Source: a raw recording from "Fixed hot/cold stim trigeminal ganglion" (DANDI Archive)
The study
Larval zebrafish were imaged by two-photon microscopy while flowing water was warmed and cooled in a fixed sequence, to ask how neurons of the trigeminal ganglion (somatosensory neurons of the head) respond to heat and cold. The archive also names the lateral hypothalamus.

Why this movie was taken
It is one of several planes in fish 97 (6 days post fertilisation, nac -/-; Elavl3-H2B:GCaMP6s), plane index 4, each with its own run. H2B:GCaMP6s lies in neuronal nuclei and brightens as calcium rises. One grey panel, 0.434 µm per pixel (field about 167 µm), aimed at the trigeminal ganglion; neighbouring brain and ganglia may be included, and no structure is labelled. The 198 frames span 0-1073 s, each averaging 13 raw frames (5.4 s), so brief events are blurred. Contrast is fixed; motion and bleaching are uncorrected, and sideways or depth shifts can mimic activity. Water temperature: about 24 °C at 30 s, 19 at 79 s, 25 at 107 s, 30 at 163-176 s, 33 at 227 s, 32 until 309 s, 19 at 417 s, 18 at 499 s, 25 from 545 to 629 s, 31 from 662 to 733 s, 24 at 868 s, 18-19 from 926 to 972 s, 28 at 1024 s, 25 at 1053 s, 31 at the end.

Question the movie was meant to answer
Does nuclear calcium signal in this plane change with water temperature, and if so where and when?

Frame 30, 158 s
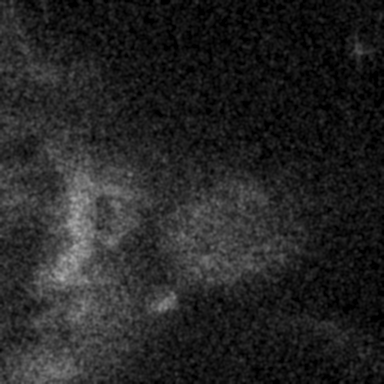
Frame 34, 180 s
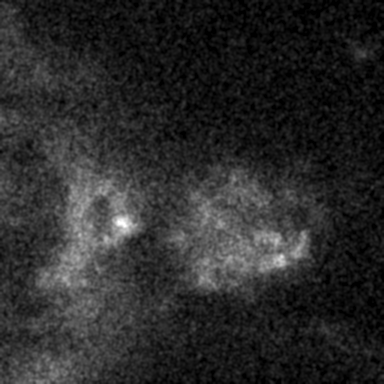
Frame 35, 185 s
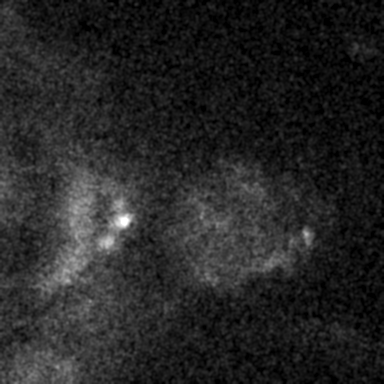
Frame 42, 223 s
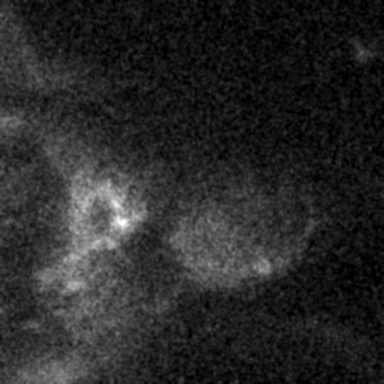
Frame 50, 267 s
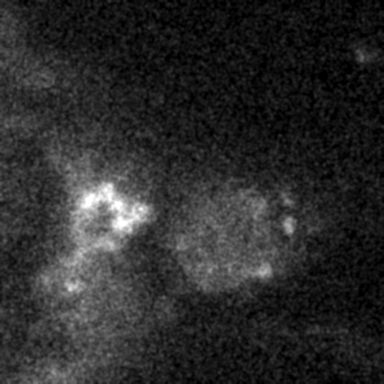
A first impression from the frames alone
The synchronous flashes each follow a rewarming from cold, so they may be a rebound or a cold-offset event. Seen in frames: the same nuclei flash together at about 131, 566 and 1035 s (frames 25, 105, 191) and mostly clear within one or two frames. My notes said no temperature step matched. Against the supplied temperatures, however, each flash comes shortly after the water has returned from 18-19 °C: about 24 s after 25 °C at 107 s, 21 s after 25 °C at 545 s, and 11 s after 28 °C at 1024 s. Each also falls close to the time the cold-driven patch goes quiet (by 142, 561 and 1019 s). No such whole-set flash was noted in steady cold, during either long warm period, or in the coolings. Inference: release from cold may trigger rebound firing or a behaviour such as a swim. There are only three events and the link was found afterwards, so coincidence remains possible.

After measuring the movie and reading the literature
Brain cells flash together; link to rewarming unproven
In one recording of one fish larva, a small group of brain-side cells lit up together three times, each about 40 seconds after chilled water had warmed again, but none of five other recordings repeated that timing, so its cause remains open.

The decisive tests cannot be run here: no tail trace, no raw-rate data, no repeat in the same plane. The test that could be run, repetition in other movies, came out against the idea: 0 of 5.

What is seen is solid but narrow. In one plane of one fish, a sparse group of brain-side nuclei fires together at 131, 566 and 1035 s. A template from two events picks out the third in 3 of 3 trials. Of 17 local peaks, 4 exceed 5 robust SD in all three events; others join one or two. Two spots at the ganglion rim also join some events, and these fire in the heat events too, so the group is not wholly separate from the ganglion.

Could processing have made it? Each frame averages 13 raw frames (5.4 s), so real synchrony is known only to about 5 s and several firings could merge into one. Averaging, fixed contrast and smoothing cannot light the same spots three times. Sharpness was not reduced, and masked brain-side shifts were ordinary at two events and under 2 px at the third. The masked ganglion shift was large at 1035 s (3.4 px), probably from its own brightening; depth shift cannot be excluded fully.

The thermal link is a correlation of three events. Temperature was flat or falling at each. Their lags after rewarming past 22 °C were 37, 40.5 and 46 s, by which time the cold patch was at or near baseline. Rotating the flash train gives P of 0.02-0.05 according to the reference chosen, uncorrected for having chosen the relation after seeing it. The earlier uniform value of 0.0002 overstated it.

With the same measure, the window 25-60 s after the crossing gives 1027/1323/1020 pixels in the main movie, but 0-139 in the other fish 97 planes, 0 in fish 83 and 26-326 in the drifting fish 50. Planes 1 and 2 of fish 97 did show mainly ganglionic bursts at 577-594 s, the best support for a link, but they also burst in heat and at 1008 s. Depth mismatch makes these negatives weak.

Cause is untested. A spontaneous or movement-linked brainstem event is my best guess, though I found no sign of movement. Brainstem activity with spontaneous swims is known. The nearest paper on temperature, PMC12151342, links temperature history and behaviour. Left as possibly new is only the timing, about 40 s after rewarming, in one recording. The record does not mention it, and no source paper was found.

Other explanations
1) Release from cold triggers the ensemble, directly or through a behaviour: about 35%. For: 3 of 3 at similar lags, after the cold patch fell; planes 1 and 2 of fish 97 also had large, mainly ganglionic events at 594 and 577-583 s on the neutral plateau. Against: 0 of 5 other movies repeat it. Brain-side pixel counts 25-60 s after the three 22 °C crossings: main 1027/1323/1020; plane 0 139/0/0; plane 1 0/11/39; plane 2 0/12/0; fish 83 0/0/0; fish 50 326/206/26, none above the 94th percentile of their own frames. A lag of 37-46 s is long for membrane rebound (established knowledge).
2) Slow endogenous rhythm: about 7%. Intervals of 435 and 469 s; two intervals cannot test it.
3) Response to slight cooling or a small warm step: about 5%. Slope was +0.010 °C/s at 566 s, and the coolings at 339-417 and 868-926 s gave no flash.
4) Displacement, focus or averaging artefact: about 3%. Spots brighten by many SD in place and sharpness is kept. Depth shift alone is not excluded by 2D registration, but would have to pick the same spots three times.

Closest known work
Nearest: PMC12151342 (opened at passages): temperature and behavioural history influence larval zebrafish swim initiation, and mixed-selectivity neurons encode temperature and behaviour. Same: temperature history can bias behaviour-linked brain activity. Different: feedback-coupled temperature fluctuations; the passages retrieved describe no flash after release from cold. Left as new, if it holds: one untuned brain-side group firing about 40 s after rewarming, from 1 recording.
PMC10545542 (opened at passages): locomotor neurons and brainstem V2a reticulospinal neurons active in spontaneous and evoked swimming; tail recorded, no temperature stimulus.
PMC7618495 (opened at passages): reticulospinal modules in spontaneous and visually or water-puff evoked swims; no temperature.
PMC6134141 (opened at passages): hindbrain cells correlated with swims; struggles excluded.
PMC5608914 (opened at passages): self-oscillating hindbrain population, period about 20 s, far faster than 435-469 s.

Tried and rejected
Uniform-random timing gave P of about 0.0002, but the windows were fitted to the events; the rotation test, which keeps their spacing, gives only 0.02-0.05 and is preferred, still uncorrected. Whole-frame transient counts are dominated by heat-driven ganglion events. Phase-correlation shifts gave false jumps where nuclei flash. An automatic search for recurring maps put the three flashes at the top in the main movie (0.68, 0.63, 0.58), but gave 2 to 226 recurrent pairs in the other five movies, many of them likely slow cold responses or drift, so it cannot identify flashes there. Fish 83 spots at 915 and 991 s resembled a counterpart but are partly cold-sustained cells, peaking in cooling and during rewarming.

